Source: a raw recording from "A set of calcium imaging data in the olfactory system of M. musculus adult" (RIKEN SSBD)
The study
In vivo two-photon GCaMP imaging at several levels of the adult mouse olfactory system, comparing activity during nasal airflow (natural breathing, artificial sniffing or continuous flow) and during odors at several dilutions.

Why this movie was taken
It is one trial of a series that also includes increased nasal airflow. Here the odor is amyl acetate 1:2000 (inferred from the file label) under artificial sniffing, one cycle per 0.6 s (inferred). The field is olfactory bulb glomeruli, with signal inferred to be mitral/tufted cell dendrites; GCaMP variant not recorded. Both panels show the same 485 x 24 µm strip. Top, gray: fluorescence. Bottom: dF/F against the mean of 36-41 s, blurred: black no change, red +30%, yellow +80%, white +150% or more, blue -25%, cyan -50%. 267 frames, 0.105 s apart, each the mean of 3 scans, cover 36.0 to 63.9 s of a 70 s recording. Stimulus times are not recorded; onset at about 43 s is inferred from other sampled trials, offset unknown. There is no breathing trace and no motion or bleaching correction; the narrow strip may cut structures off, and movement can mimic signal.

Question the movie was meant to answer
Does fluorescence along the strip change around the presumed odor time, where, in which direction, and is it related to the sniff cycle?

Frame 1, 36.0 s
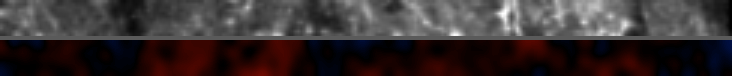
Mitral and tufted cells, the output neurons of the olfactory bulb, send apical dendrites into glomeruli, where olfactory sensory neurons expressing the same receptor converge and release glutamate. GCaMP brightens as calcium enters the active dendrites, so each glomerulus reports one receptor channel, shaped by local inhibitory interneurons. Sensory neurons are known from other work to respond to airflow pressure as well as odorants, so artificial sniffing alone can drive this circuit rhythmically. The experiment will add dilute amyl acetate and ask which glomeruli are excited, which are suppressed, and whether they follow the 0.6 s sniff.

The tissue is now in its presumed pre-odor state. Fine bright processes and mottled neuropil, probably dendritic tufts, fill patches separated by dim gaps that may be glomerular borders or vessels. Fluorescence is already uneven relative to baseline: one stretch about 100 µm long, between two dim gaps, sits modestly above its mean, with weaker rises farther along and slight dips beside them. Because this frame belongs to the baseline window, these differences probably reflect ongoing or sniff-driven activity, though noise, bleaching or small movements could produce them too. A single frame cannot show rhythm, and each cycle will span only about six frames.

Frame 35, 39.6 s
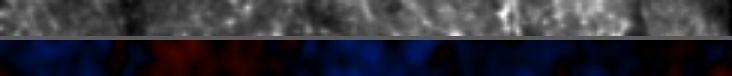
The output dendrites pulse with every artificial sniff, although no odor has presumably been given. At the opposite end and in the middle, calcium rises and falls six times between 36.0 and 39.5 s, about 0.6 s apart, each swing running from roughly 5-12% above the mean to 6-11% below it. This fits airflow pressure driving sensory glutamate release once per sniff, as known from other work, with calcium clearing in between.

Glomerular regions keep different timing. The 100 µm stretch swings about half as far and peaks 0.1 s or less before the opposite end and middle. Dendrites between the bright processes and the last gap swing by only about 2%, nearly opposite to the others, and those past the gap hardly swing at all. Receptor-specific airflow drive, local inhibition or a different mix of mitral and tufted cells could set these phases; in other work the two cell types lock to different parts of the sniff (PMC7378796).

The visible processes do not shift noticeably with the pulses, and neighbours with different phases are hard to explain by one uniform movement, though an axial component cannot be excluded. Averaged over a sniff, calcium stays within about 3% of its mean.

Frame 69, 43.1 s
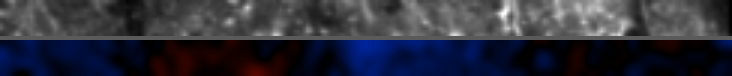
The output dendrites continue their sniff-linked pulsing and show no clear odor response yet. The opposite end and middle complete another six or so cycles about 0.6 s apart, with highs near 40.4, 40.9, 41.6, 42.2 and 42.8 s, and the 100 µm stretch again peaks slightly earlier. The regular period in the absence of a response fits airflow-driven sensory input, with calcium falling between sniffs.

The pulses vary a little from sniff to sniff. The 100 µm stretch barely reaches its mean at 41.5 s but is clearly raised at 42.7 s, so its drive or local inhibition changes between cycles. The middle keeps swinging above and below baseline, while its average level slips by about 4% between 41.2 and 42.5 s. That slip is too small and too early to call odor suppression; slow changes in sensory drive, inhibition or focus could cause it. Dendrites past the last gap stay near baseline with almost no rhythm, so uniform movement or bleaching is a poor explanation for the pulses.

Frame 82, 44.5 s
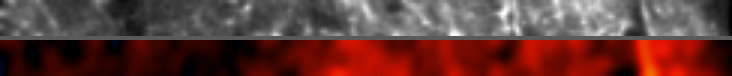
The output dendrites now begin a rise larger and broader than a sniff pulse, probably the odor response, and glomerular regions join in order. Dendrites past the last gap lead: they lift above their quiet baseline by 43.7-43.8 s, reach about 20% by 44.1 s and about 25% by 44.5 s, with about 40% along the gap edge. Dendrites between the bright processes and that gap follow from about 44.0 s and reach roughly 15-20%. The middle also departs from its rhythm at 44.0-44.2 s, failing to fall below baseline between sniffs, then climbs above 20% at 44.5 s.

The opposite end and the 100 µm stretch do not join. They keep their usual pulses, at 43.4 and 44.0 s for the opposite end and at 43.2, 43.9 and 44.5 s for the stretch, and fall below baseline in between.

Receptors with different amyl acetate sensitivity, plus local inhibition, probably set which glomeruli respond and how soon. Movement could exaggerate the narrow edge signal, but not easily a broad rise that spares half the strip.

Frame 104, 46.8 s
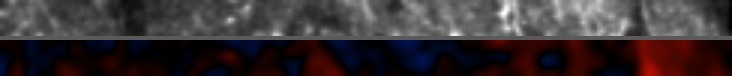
The odor response peaks and then fades by about half, on top of the continuing sniff rhythm. Averaged over a sniff, the dendrites past the last gap peak near 22% at 44.9 s and are still about 13% up by 46.7 s, while the gap edge falls from about 40% to 22%. Dendrites between the bright processes and that gap peak at about 15-22% and end at 5-9%. Adaptation of the sensory neurons is a likely cause, as habituation of glomerular responses after 30 s of odor was traced to reduced peripheral input (PMC4585128); local inhibition could add to it.

The middle dendrites respond too, but only for about 2 s. Their sniff peaks shrink from above 20% at 44.5 s through 45.1 and 45.8 s to about 9% at 46.4 s, and the lows between them sink from above baseline to about 10% below it by 46.7 s. Odor drive therefore lifts several pulses in a row before the average returns to baseline.

The opposite end and 100 µm stretch keep pulsing without a comparable lift; the opposite end only has two larger pulses, at 45.8 and 46.3 s. The region past the gap now carries small pulses too, as sniff-by-sniff odor delivery would produce.

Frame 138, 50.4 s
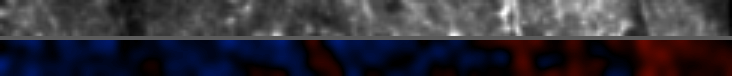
The output dendrites past the last gap hold their odor-period excitation, declining only slowly. Averaged over a sniff they go from about 13% to 10% above baseline, with small rises and falls at individual sniffs, and the gap edge goes from about 20% to 14%. Continued receptor drive probably sustains this after the early adaptation. Dendrites between the bright processes and the gap stay weakly raised, by about 3-9%.

The middle and opposite end keep pulsing every 0.6 s without a break. Both have their largest pulses of this period at 48.8 s, about 13% above baseline, and both still fall below baseline between sniffs, so neither has entered a lasting low. Their sniff averages stay within about 5% of baseline. Only the 100 µm stretch settles slightly lower, by about 3% from 48.5 s, with its peaks now barely reaching baseline. Weak inhibition recruited by odor could do this, as could a small change in airflow drive or focus.

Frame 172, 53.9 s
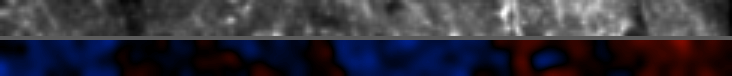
The output dendrites past the last gap stay excited at about 6-10% above baseline, still slowly declining and rippling weakly with the sniffs, so their receptor drive probably persists. The gap edge weakens from about 14% to 9%.

The middle and opposite end continue to pulse every 0.6 s around slightly lowered averages rather than holding a low state. The opposite end averages about 4% below baseline from 50.9 to 52.1 s, then returns to it by 53.3 s; the 100 µm stretch recovers with it and regains clear pulses at 52.9 and 53.5 s. The middle averages up to 3% below baseline and recovers by 53.8 s. Odor-recruited inhibition could lower calcium this much, but the recovery while the last region is still excited makes a slow change in airflow drive, brain state or focus equally possible. Bleaching cannot reverse.

Between the bright processes and the last gap, small raised and lowered patches keep their places over a weak average excitation. The fine structure along the whole strip has moved by about 0.1 µm since baseline, so slight tissue shift may shape these patches and the narrow gap edge.

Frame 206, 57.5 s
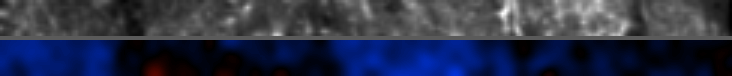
The output dendrites past the last gap lose their odor-period excitation abruptly. Averaging about 7% above baseline at 55.1 s, they fall halfway at about 55.8 s and sit 2-4% below baseline from 56.3 s. The rise lasted about 12 s. Adaptation would fade gradually, so the odor ending and calcium clearing is the likely cause, although stimulus times are not recorded.

The other regions that joined the odor response step down at the same moment, and past baseline: dendrites between the bright processes and the gap by 6-8%, the bright processes and the middle by about 5%. The opposite end and 100 µm stretch, which had not joined, show no such step. A post-odor undershoot, from lasting inhibition or adapted sensory neurons, fits this match. The fine structure of the tissue returns toward its baseline more slowly, so movement alone does not explain the step, and bleaching would be neither sudden nor selective.

The middle keeps pulsing with every sniff, from about baseline down to 13% below it. Its swings are as large as before while their average drops, so weaker airflow drive is unlikely.

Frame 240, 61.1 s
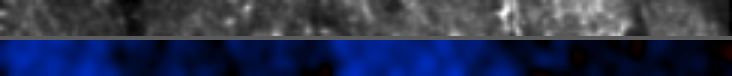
The glomerular circuit stays in its late, probably post-odor state, with sniff pulsing intact at a lowered level. The middle dendrites still rise and fall every 0.6 s, from near baseline to about 13-16% below it, and average 5-9% below it. Dendrites between the bright processes and the last gap average 2-6% below baseline and those past the gap 1-3% below, so the odor-period excitation does not return.

The opposite end slides too, from about 2-4% below baseline on average to nearly 8% below at 60.5 s, before partly recovering. Its pulses also keep their size. The 100 µm stretch between these two regions stays within about 3% of baseline and keeps its regular, slightly earlier peaks. Uniform bleaching fits neither the sparing of this stretch nor the partial recovery. Lingering inhibition, adapted sensory neurons or uneven focus drift could lower the averages; weaker airflow drive fits poorly, because the swings do not shrink.

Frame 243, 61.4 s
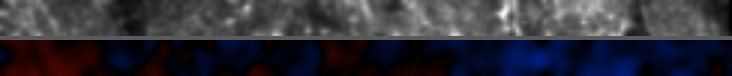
The output dendrites show one sniff-linked calcium pulse, and glomerular regions join at slightly different times. The 100 µm stretch rises first, weakly above baseline by 61.2 s. The opposite end and middle follow by 61.3 s: by 61.4 s the former is raised by about 4-5% and the middle has climbed from about 14% below baseline to around it, while the 100 µm stretch is already falling back. Receptor-specific airflow drive and local inhibition could set this order. A rise taking about 0.3 s, half a sniff, belongs to the same 0.6 s rhythm seen since before the odor.

Dendrites between the bright processes and the last gap instead slip lower as the others peak, and those past the gap show no matching rise. Local inhibition or cells locked to the opposite sniff phase could cause this; a sniff-linked focus shift remains possible, although the gap edge does not flicker with the pulse.

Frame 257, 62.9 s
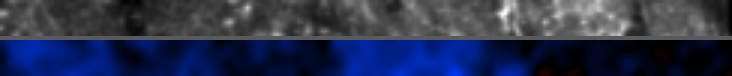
The output dendrites go through roughly two further calcium cycles of the sniff rhythm. The opposite end and middle fall below baseline by 61.6 s and are lowest at 61.7 s, recover to near baseline at 61.9-62.0 s, sink by 62.2-62.4 s, recover again at 62.6 s and are low again by 62.9 s. Lows about 0.6 s apart fit airflow driving sensory glutamate release each sniff, with calcium clearing in between. The peaks vary slightly but do not shrink: the middle returns to about baseline each time, and the opposite end is a little higher at 62.6 than at 61.9 s.

The 100 µm stretch keeps different timing: it is already above baseline at 61.8 s and regains raised patches by 62.4 s, before the others recover. Its receptor or local inhibition may set an earlier sniff phase.

Dendrites between the bright processes and last gap run opposite throughout, lowest at 61.4, 61.9-62.0 and 62.6 s, when the others peak, and nearest baseline around 61.7, 62.1 and 62.9 s. Lateral inhibition or cells preferring the opposite sniff phase could do this; sniff-linked focus movement is possible but would have to reverse sign sharply at the bright processes.

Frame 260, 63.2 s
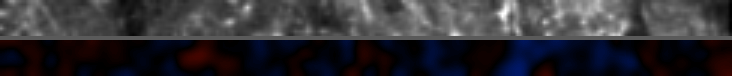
The output dendrites begin another fast calcium pulse, and the order of recruitment again suggests one sniff reaching differently timed glomerular channels. The 100 µm stretch leads, gaining raised patches by 63.0 s while the opposite end and middle are still low. The opposite end nears baseline by 63.1 s and is weakly raised at 63.2 s; the middle climbs later, to around baseline with a few raised patches, as the 100 µm stretch starts to fade. This high comes about 0.6 s after the last one, matching the nominal sniff, and the staggered order argues against a single uniform focus shift. Receptor-specific airflow drive or local inhibition probably sets the lag.

Dendrites between the bright processes and the last gap again slip mildly low as the others rise. Lateral inhibition or an opposite sniff phase could do this; sniff-linked movement is less likely, since the thin raised bands at the edges of the region past the gap show no steady sniff rhythm of their own.

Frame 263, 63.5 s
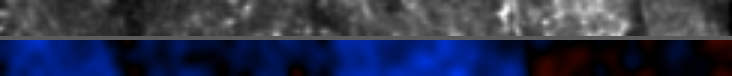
The output dendrites now go through the falling half of the sniff cycle, as calcium is cleared and sensory drive probably lapses between airflow pulses. The 100 µm stretch loses its raised patches by 63.3 s. The opposite end and middle slip just below baseline at the same time, then fall steadily to about 12-15% below it by 63.5 s, with small patches near 20% below. This low comes about 0.6 s after the one at 62.9 s, adding another cycle that fits the nominal sniff. The 100 µm stretch falls less and is already slightly less low at 63.5 s, while the middle is still sinking, so it may again be starting its rise first.

Dendrites between the bright processes and the last gap move the opposite way, from mildly low to patchily raised, with a sharp border at the bright processes. Relief from lateral inhibition could do this, as could a different sniff phase; sniff-linked focus movement remains possible, though the processes hold their positions. Dendrites past the gap stay near baseline, apart from their far edge.

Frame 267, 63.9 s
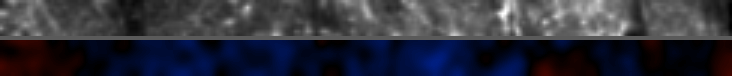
The output dendrites run through one more sniff-linked calcium cycle, in the same order as before. The 100 µm stretch leads, with raised patches by 63.6 s while the opposite end and middle are still low. The opposite end is weakly raised at 63.7 s and about 8% up at 63.8 s; the middle only reaches around baseline. By 63.9 s the 100 µm stretch and middle are mildly low again, and the opposite end is fading. This peak follows the one at 63.2 s by about 0.6 s. A repeated lag is better explained by receptor channels with different airflow timing or local inhibition than by uniform focus movement, though locking remains unproven without a breathing trace.

Dendrites between the bright processes and the last gap again lose their raised patches as the others peak, then partly regain them, fitting lateral inhibition, a different sniff phase or movement. Those past the gap stay near baseline: their sustained odor-period excitation has not returned, while airflow-like modulation persists elsewhere.

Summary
Olfactory sensory neurons sharing a receptor release glutamate in one glomerulus, where mitral/tufted dendrites take up calcium and local interneurons shape the response. From the first second to the last, dendrites at the opposite end, in the 100 µm stretch and in the middle pulse about every 0.6 s, by about 8% either side of their average at the opposite end and in the middle and about half that in the stretch. At 43.7-43.8 s dendrites past the last gap brighten first, peaking near 22% on a sniff average (about 40% along the gap edge); dendrites between the bright processes and the gap and those in the middle follow from about 44.0 s. The middle returns to its previous average within about 2-3 s. The region past the gap adapts but stays raised until about 55.8 s, when all the responding regions step down within about a second to below baseline. The middle then averages 5-9% below baseline but pulses as strongly as before. The opposite end and 100 µm stretch show no odor step.

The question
Yes for the change and its place; largely for the sniff relation. Fluorescence rises at the presumed odor time over about half the strip, lasting 12 s past the last gap and, weakly, before it, and only 2-3 s in the middle. In the companion trial of increased airflow on the same strip, the change starts and ends at the same times, but the opposite end, 100 µm stretch and middle rise strongly while the dendrites beyond the bright processes hardly change. So the lasting rise here is best read as odor excitation, not extra airflow, and 43.7-55.8 s as the probable stimulus period. No region is clearly suppressed during the odor; the responding regions undershoot after it. The sniff relation is strong throughout: the period is 0.60 s, it precedes the odor, and its size barely changes with the odor in the opposite end and middle. Locking to airflow is still unproven without a breathing trace, stimulus times are inferred, and each condition is one trial. A slow shift of about 0.1 µm during the odor may add to the narrow edge signal but follows a slower course than the response.

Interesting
1. The 100 µm stretch leads the opposite end by about 70 ms, in every part of the movie and also in the airflow trial. Its receptor channel may respond earlier to airflow, or inhibition may end its response sooner. Confident of the lag, unsure of the cause; align cycles to a pressure trace while imaging sensory terminals.

2. Odor and airflow seem to drive different glomeruli. Regions with strong sniff pulses gain little lasting odor response, whereas the region past the gap has almost no rhythm before or after the odor and gains only a weak one during it. Moderate confidence; repeat trials with odor, clean air and continuous flow.

3. Dendrites between the bright processes and last gap pulse weakly and nearly opposite to the others throughout, with the phase flipping at the bright processes and moving about 0.1 s earlier during the odor. Lateral inhibition, or mitral and tufted cells preferring different sniff phases as in other work (PMC7378796), could explain it. Moderately sure of the phase, unsure of the cause, since axial movement is not excluded; co-image a calcium-insensitive marker, then block inhibition locally.

